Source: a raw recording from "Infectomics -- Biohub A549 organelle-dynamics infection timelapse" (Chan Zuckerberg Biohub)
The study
Live human A549 lung adenocarcinoma cells carrying a fluorescent organelle reporter are imaged in 3D over time on Mantis, a label-free and light-sheet fluorescence microscope, uninfected or with Zika or Dengue virus.

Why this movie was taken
It is one of six fields from the Zika well B2 (MOI 5), in a collection made to compare organelle dynamics between conditions; with this marker there are also 12 uninfected and 12 Dengue fields. Nobody chose it for what it shows. Top panel: fluorescence, green = G3BP1, a cytosolic protein that gathers in stress granules. A viral sensor (magenta) is listed, but only background shows in this well, so no channel tells which cells are infected. Bottom panel: label-free phase of the same field, one plane. 44 frames, 27.6 min apart, from 4 h to 23.8 h after infection (taking the archive's 'hours post perturbation' as the first frame); 0.183 µm per pixel. Fluorescence is a projection that may not span the cells' whole depth, shown at gamma 0.7 and fixed contrast; the brightest parts can saturate. Bleaching, drift and focus are uncorrected. Fields of one well may overlap, so they are not independent replicates.

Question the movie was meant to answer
Does the distribution or brightness of G3BP1, or the cells' appearance, change over these hours after adding Zika virus, and if so when and in which cells?

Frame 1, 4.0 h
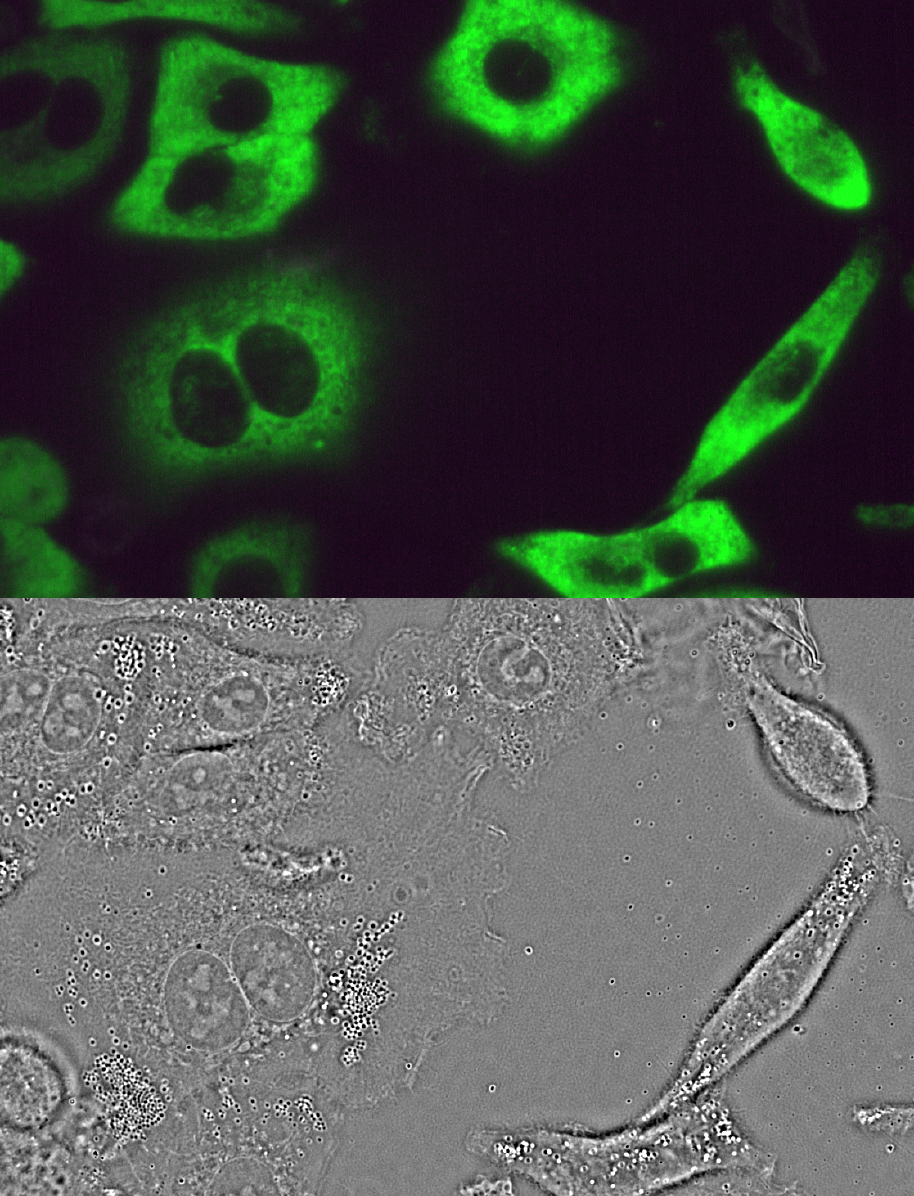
These A549 lung epithelial cells carry labelled G3BP1, an RNA-binding protein that normally stays dissolved in the cytosol. When stress kinases such as PKR, which senses double-stranded RNA, phosphorylate eIF2α, translation initiation stalls. Untranslated mRNA then accumulates, and G3BP1 condenses with it into stress granules. Zika virus replicates its RNA on remodelled ER membranes. In other studies it restrains stress-granule assembly and draws on G3BP1 to support its own replication, so infection could produce granules, suppress them or redistribute the protein.

At 4 h the cells appear largely unstressed: G3BP1 fills the cytoplasm smoothly, is largely excluded from nuclei, and forms no clear granule population. One small spot at the edge of the large binucleate cell's cytoplasm is too little to call a stress granule. Reporter level varies widely between cells, probably reflecting expression and cell thickness; the binucleate cell's broad, thin lamella gives almost no signal. Phase shows intact nuclei with nucleoli, and clustered round, refractile bodies that are probably lipid droplets or vesicles. Flat, spread cells coexist with spindle-shaped ones and a rounded one, a mixture that cannot be attributed to virus. Viral RNA and protein are probably still scarce this early, and nothing here identifies infected cells.

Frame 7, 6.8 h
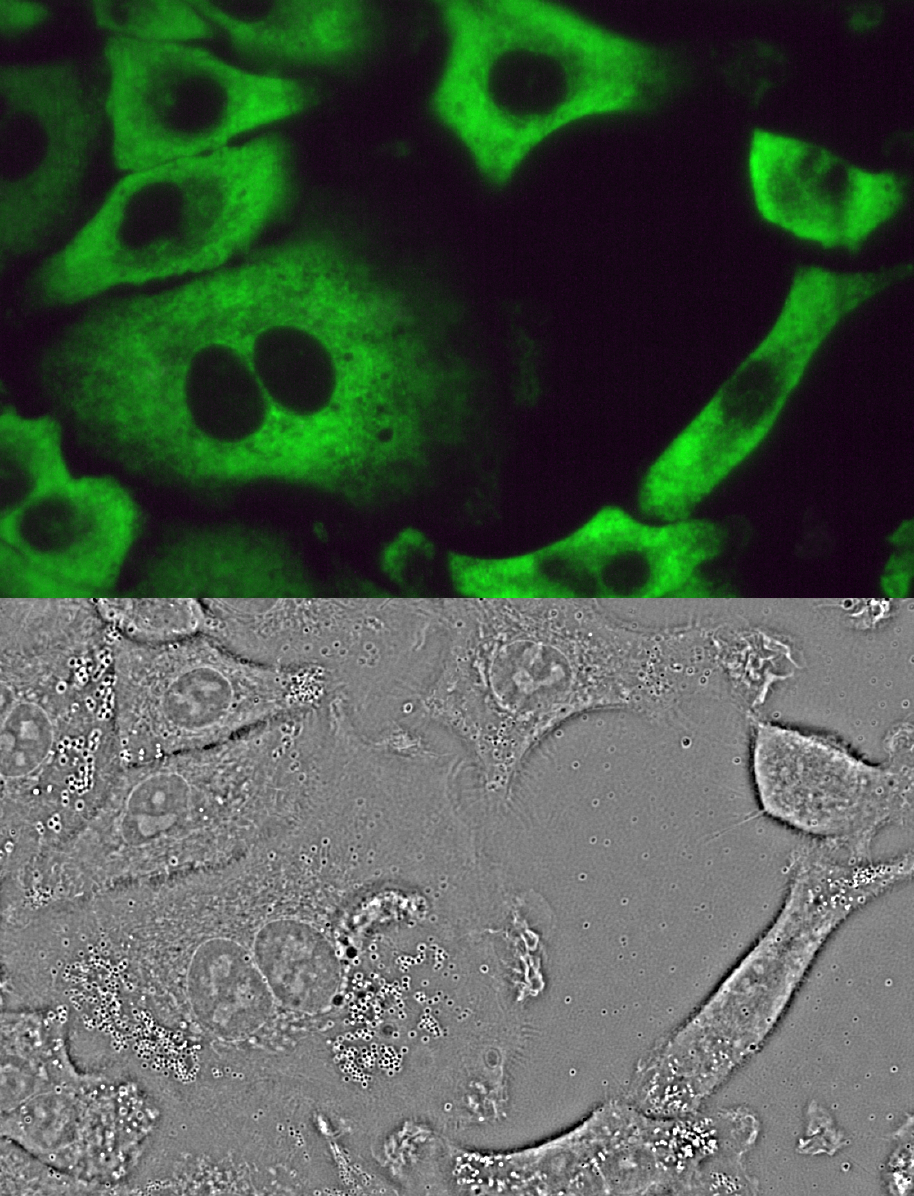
G3BP1 stays dissolved in the cytosol through 6.8 h, so no visible stress-granule response has begun: the cytoplasm remains smooth, nuclei still exclude the protein, and the binucleate cell's lone edge spot is gone. Small dark holes beside that cell's nuclei coincide with round bodies in phase, so they are probably vacuoles or droplets displacing cytosol. Its refractile bodies also loosen from a tight cluster and spread outward, probably by organelle transport.

The main activity is adhesion and motility. The upper isolated cell, if it is the same one throughout, alternates between elongated and compact within half-hour intervals, suggesting weak, changing attachment. The spindle cell's lower tip blunts while its upper end broadens, and the rounded cells at the lower left flatten.

Reporter signal grows in the binucleate cell's thin periphery, which phase shows was already spread at 4 h. Cytosol may have moved outward, but a focus shift is also plausible, so this is not evidence of rising G3BP1. Nothing here is attributable to Zika.

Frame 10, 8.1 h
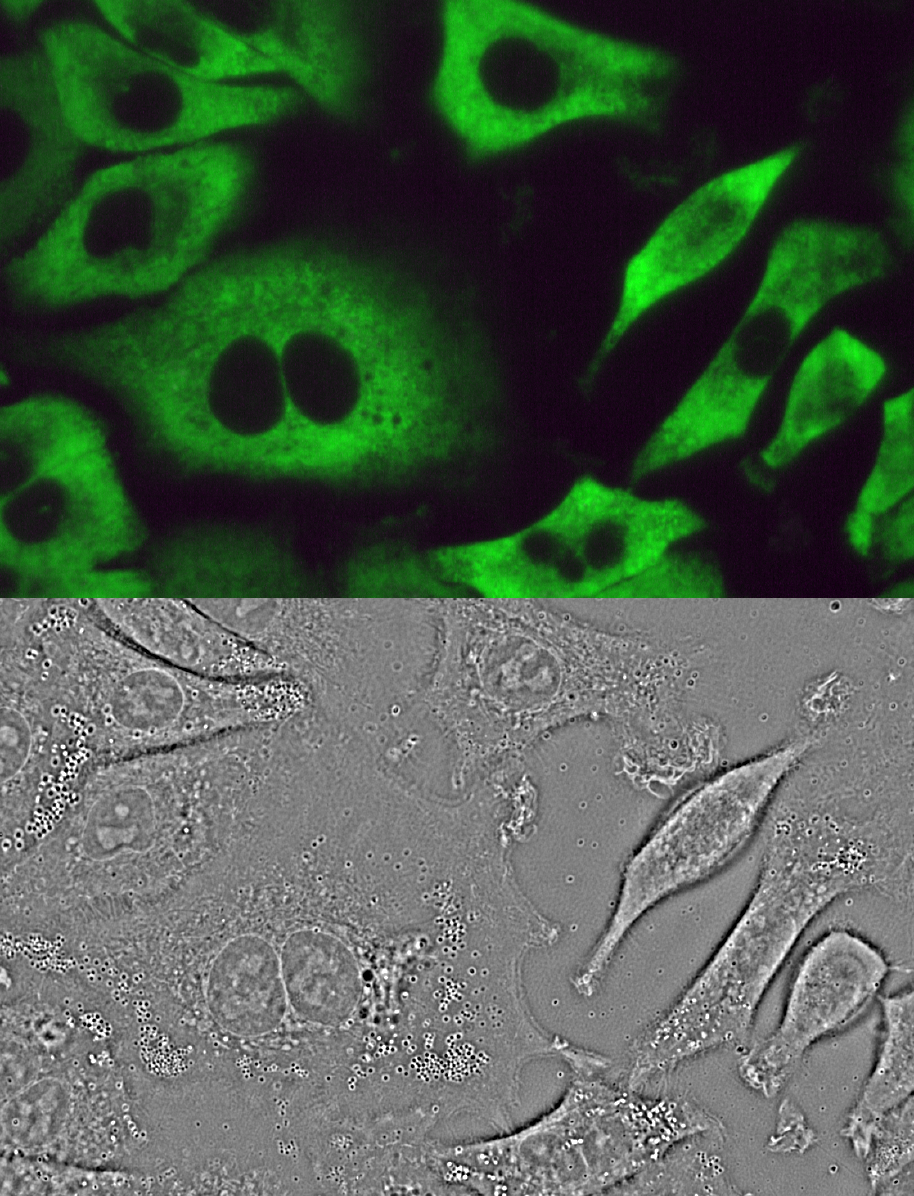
G3BP1 remains dissolved through 8.1 h. Even the cells changing shape fastest form no clear granules, so extensive cytoskeletal remodelling here is not accompanied by a visible stress-granule response. That does not tell us whether virus is absent, replicating quietly or suppressing assembly.

Migration dominates. The upper isolated cell, compact at 7.7 h, stretches into a spindle by 8.1 h with a long, thin process reaching into the open space, probably through protrusion and uneven release of adhesions. A second cell enters beside the older spindle cell. That older cell spreads its upper end into a broad, dimmer lamella while its lower tip tapers again, so the earlier blunting was transient. Its dimming probably reflects thinning rather than G3BP1 loss.

In the binucleate cell, round bodies disperse farther and more small holes appear in the reporter where they lie, supporting cytosol displacement. Its thin margin also reaches farther into the gap, with concave edges between anchored points.

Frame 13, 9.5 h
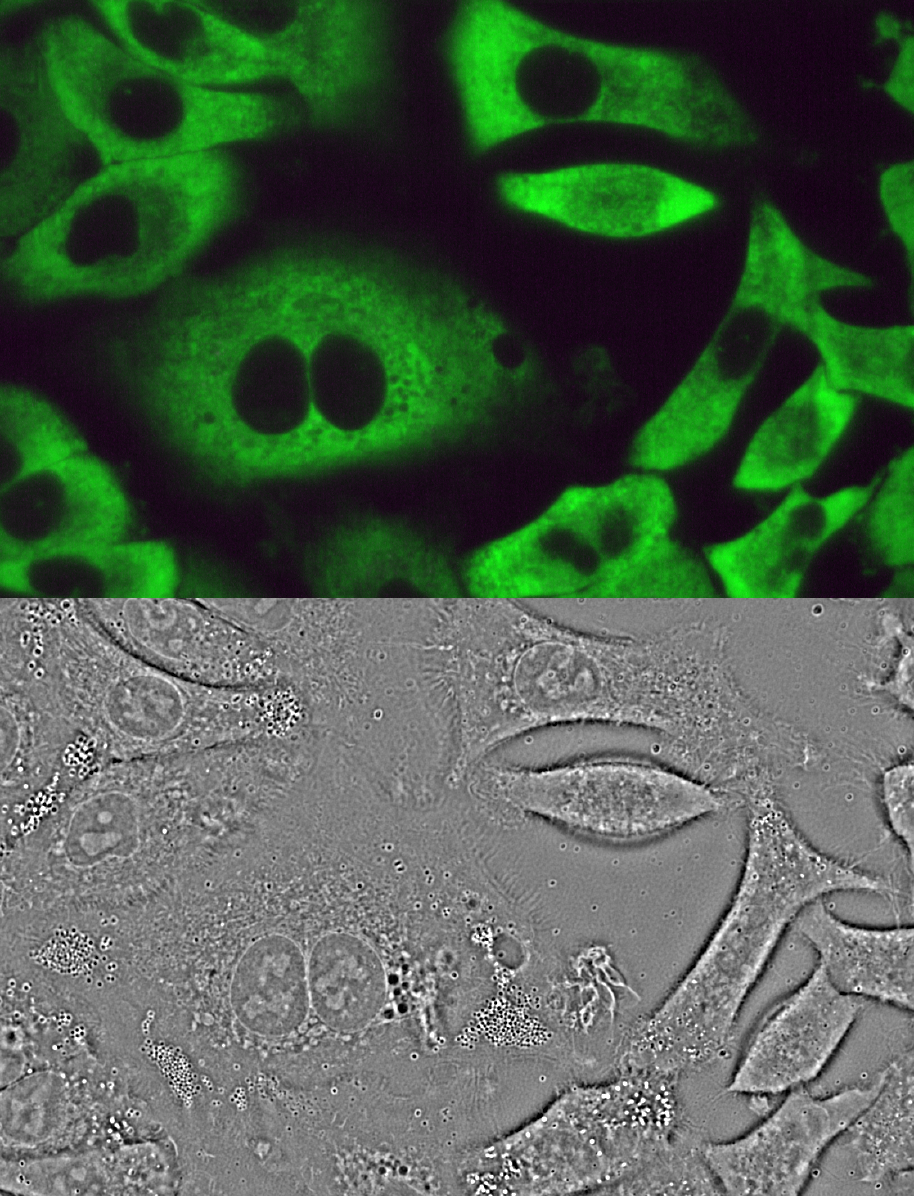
G3BP1 remains dissolved through 9.5 h, with no clear stress granules even in cells that change shape completely, so any infection has not yet produced a visible granule response.

The upper spindle cell repolarizes. Its lower process thins to a thread as the cell body moves away, a new corner forms by 9.1 h, and by 9.5 h the thread has gone and the cell lies lengthwise under its polygonal neighbour. That process therefore behaved as a trailing tail, not the outward-reaching protrusion I suggested at 8.1 h. The older spindle cell's broad lamella collapses into two pointed arms, probably held by remaining adhesions, as another cell moves in against it.

In the binucleate cell, the round bodies gather again into tight clumps, so their dispersal was reversible. Beside one clump, a large vacuole appears by 9.5 h as a phase ring that excludes G3BP1. Zika causes extensive vacuolation in some cells, but a single vacuole could equally be a macropinosome.

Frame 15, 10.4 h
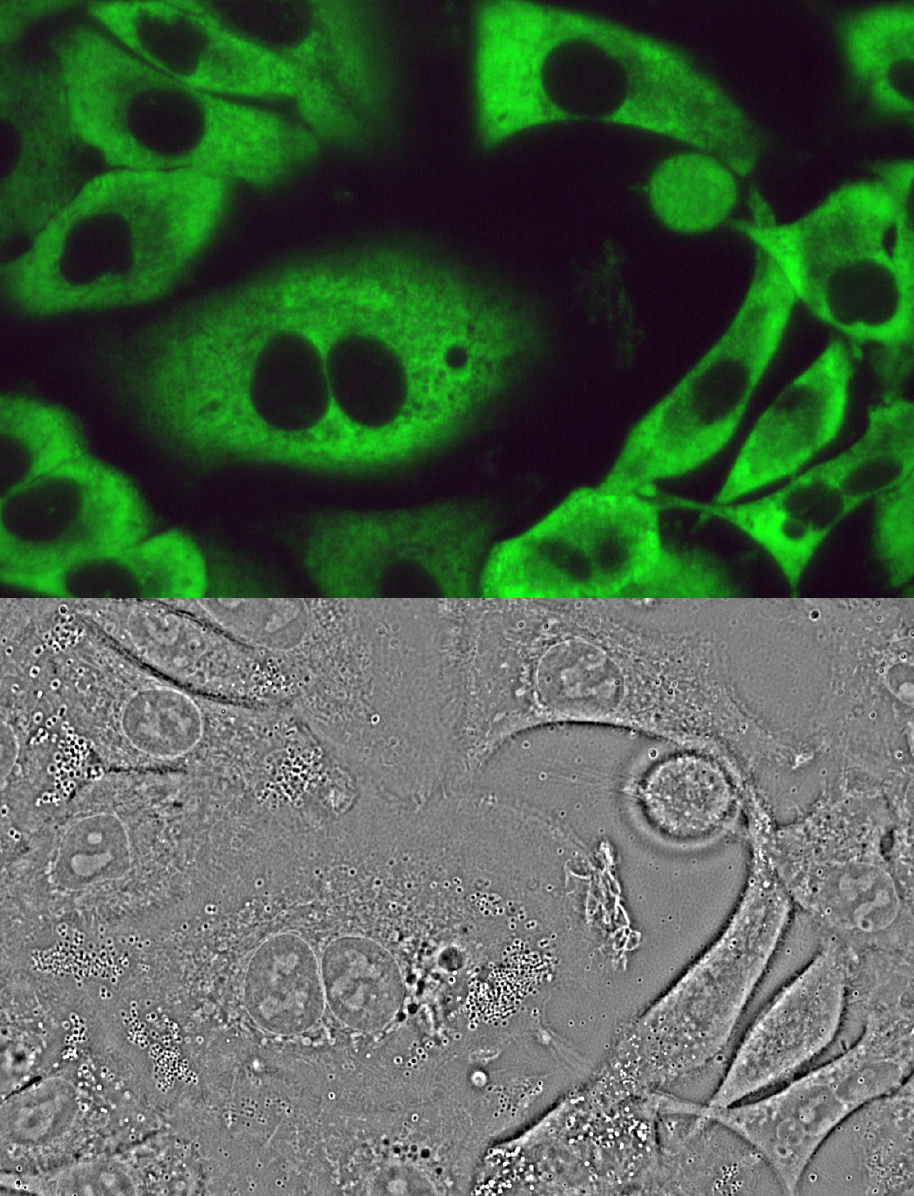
G3BP1 remains dissolved through 10.4 h, with no clear stress granules, even as the upper spindle cell undergoes the most abrupt shape change so far. That cell is still a tapered spindle at 10.0 h, but by 10.4 h it is a smooth sphere with a bright phase halo, and fine threads, probably retraction fibres, still reach out from it. G3BP1 fills it evenly with no nuclear gap. Mitotic rounding with nuclear-envelope breakdown would explain this, but no chromosomes are resolved and its nucleus was already poorly outlined when spindle-shaped. Simple detachment is possible; the absence of blebs or fragments argues against advanced apoptosis.

The older spindle cell withdraws its side arm by 10.0 h and narrows, while its lower-right neighbour extends a thin process.

In the binucleate cell, the vacuole moves toward the nuclei and shrinks. This fits a maturing macropinosome better than progressive Zika-induced vacuolation, though its contents remain unknown.

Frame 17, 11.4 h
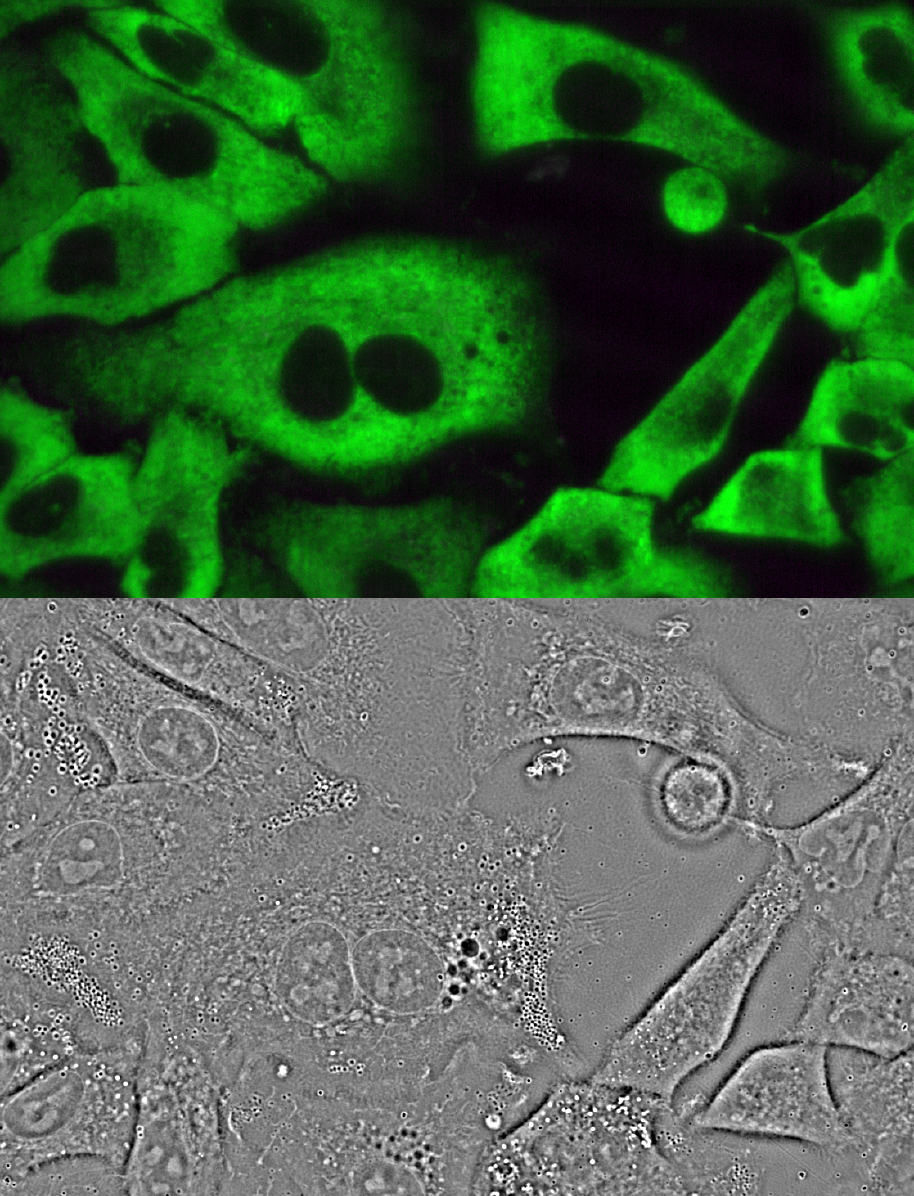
G3BP1 stays dissolved in the cytosol through 11.4 h, with no clear stress granules, while cells keep remodelling. Many cells brighten together, which could reflect focus or thickness as readily as more protein.

The rounded cell shrinks from about 13 to 10 µm across and brightens. No metaphase plate, cleavage furrow or paired daughter is visible, so my mitosis suggestion at 10.4 h is weakened. Volume loss in a detached, perhaps dying, cell now looks plausible, though a hidden daughter or a changed optical section could also explain it. It still has no obvious blebs or fragments.

In the binucleate cell, refractile bodies stream toward the outer margin by 10.9 h. By 11.4 h that margin has a sharper reporter edge with fine fibres beyond it, as if its thin lamella retracted. More dark, round vacuole-like bodies collect beside the nuclei, so progressive vacuolation deserves watching, but this is not Zika-specific.

The second spindle cell blunts, then spreads into a four-cornered shape, as its neighbour withdraws its thin process.

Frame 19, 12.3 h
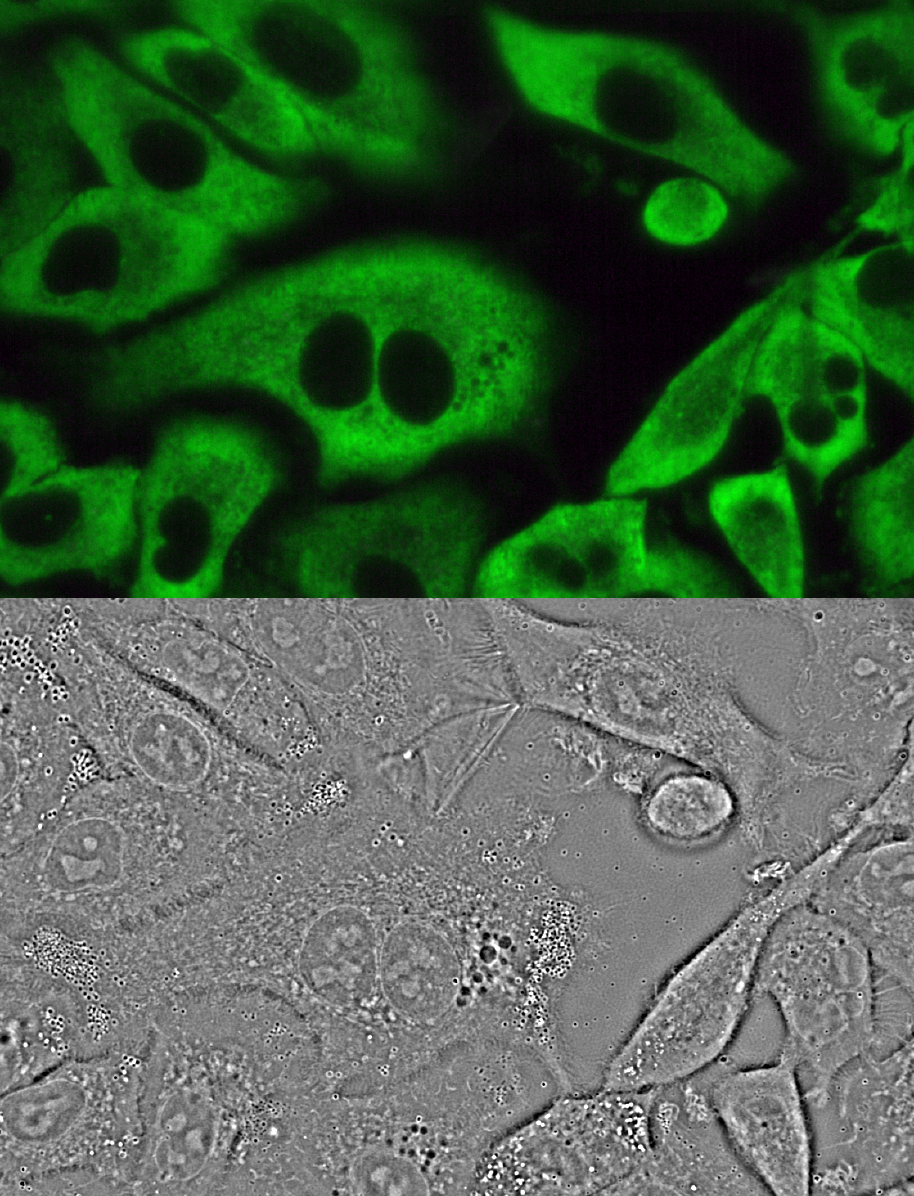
G3BP1 remains dissolved through 12.3 h, with no clear stress granules. The shared brightening at 11.4 h partly reverses across many cells, which argues for a focus or thickness effect rather than rising protein.

The rounded cell widens again to an oval of about 13 by 10 µm and stays smooth, so its apparent shrinkage at 11.4 h was not progressive, weakening my dying-cell suggestion. It may be starting to respread, but no daughter or completed division is visible.

Adhesion turnover continues elsewhere. The polygonal cell above it pulls its broad side into a point, leaving stiff fibres and a folded, thin sheet probably anchored at old adhesions. The four-cornered cell contracts to an oval by 11.8 h, then respreads as a wedge. Its neighbour, whose several G3BP1-free compartments probably reflect a lobed or fragmented nucleus, moves against the spindle cell.

In the binucleate cell, more small holes exclude G3BP1 beside the nuclei, matching persistent phase vacuoles. This modest vacuolation remains confined mainly to one cluster and is not Zika-specific.

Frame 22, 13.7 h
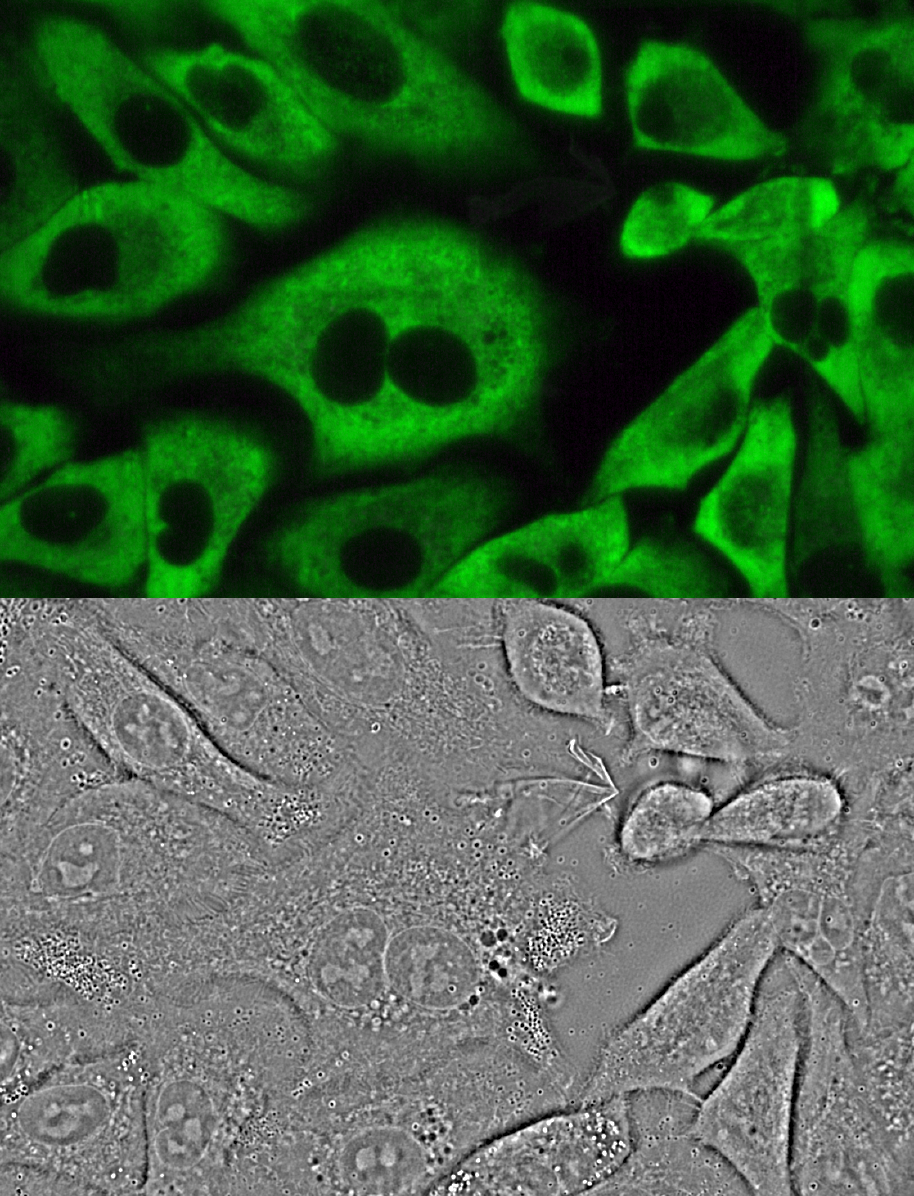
The polygonal upper cell divides, the first clear mitosis in this field. It still has a G3BP1-free nucleus at 12.3 h. By 12.7 h it has rounded into an oval ringed by retraction fibres and the nuclear gap has gone, as expected once the envelope breaks down. At 13.2 h two daughters lie joined by a thin bridge. By 13.7 h they are flattening, and dim nuclear areas return as rebuilt nuclei again exclude G3BP1. Its withdrawal at 12.3 h was therefore probably premitotic rounding, not just adhesion turnover.

This division completes within about an hour, whereas the rounded cell below has stayed single for over three, making normal mitosis unlikely there. It now grows a point and touches a migrating newcomer, which argues against death.

The cell with the lobed nucleus moves up past the spindle cell, keeping its separate compartments. In the binucleate cell, vacuole holes become fewer, so vacuolation is not progressing. No clear stress granules form, and cycling continues in at least one cell of unknown infection status.

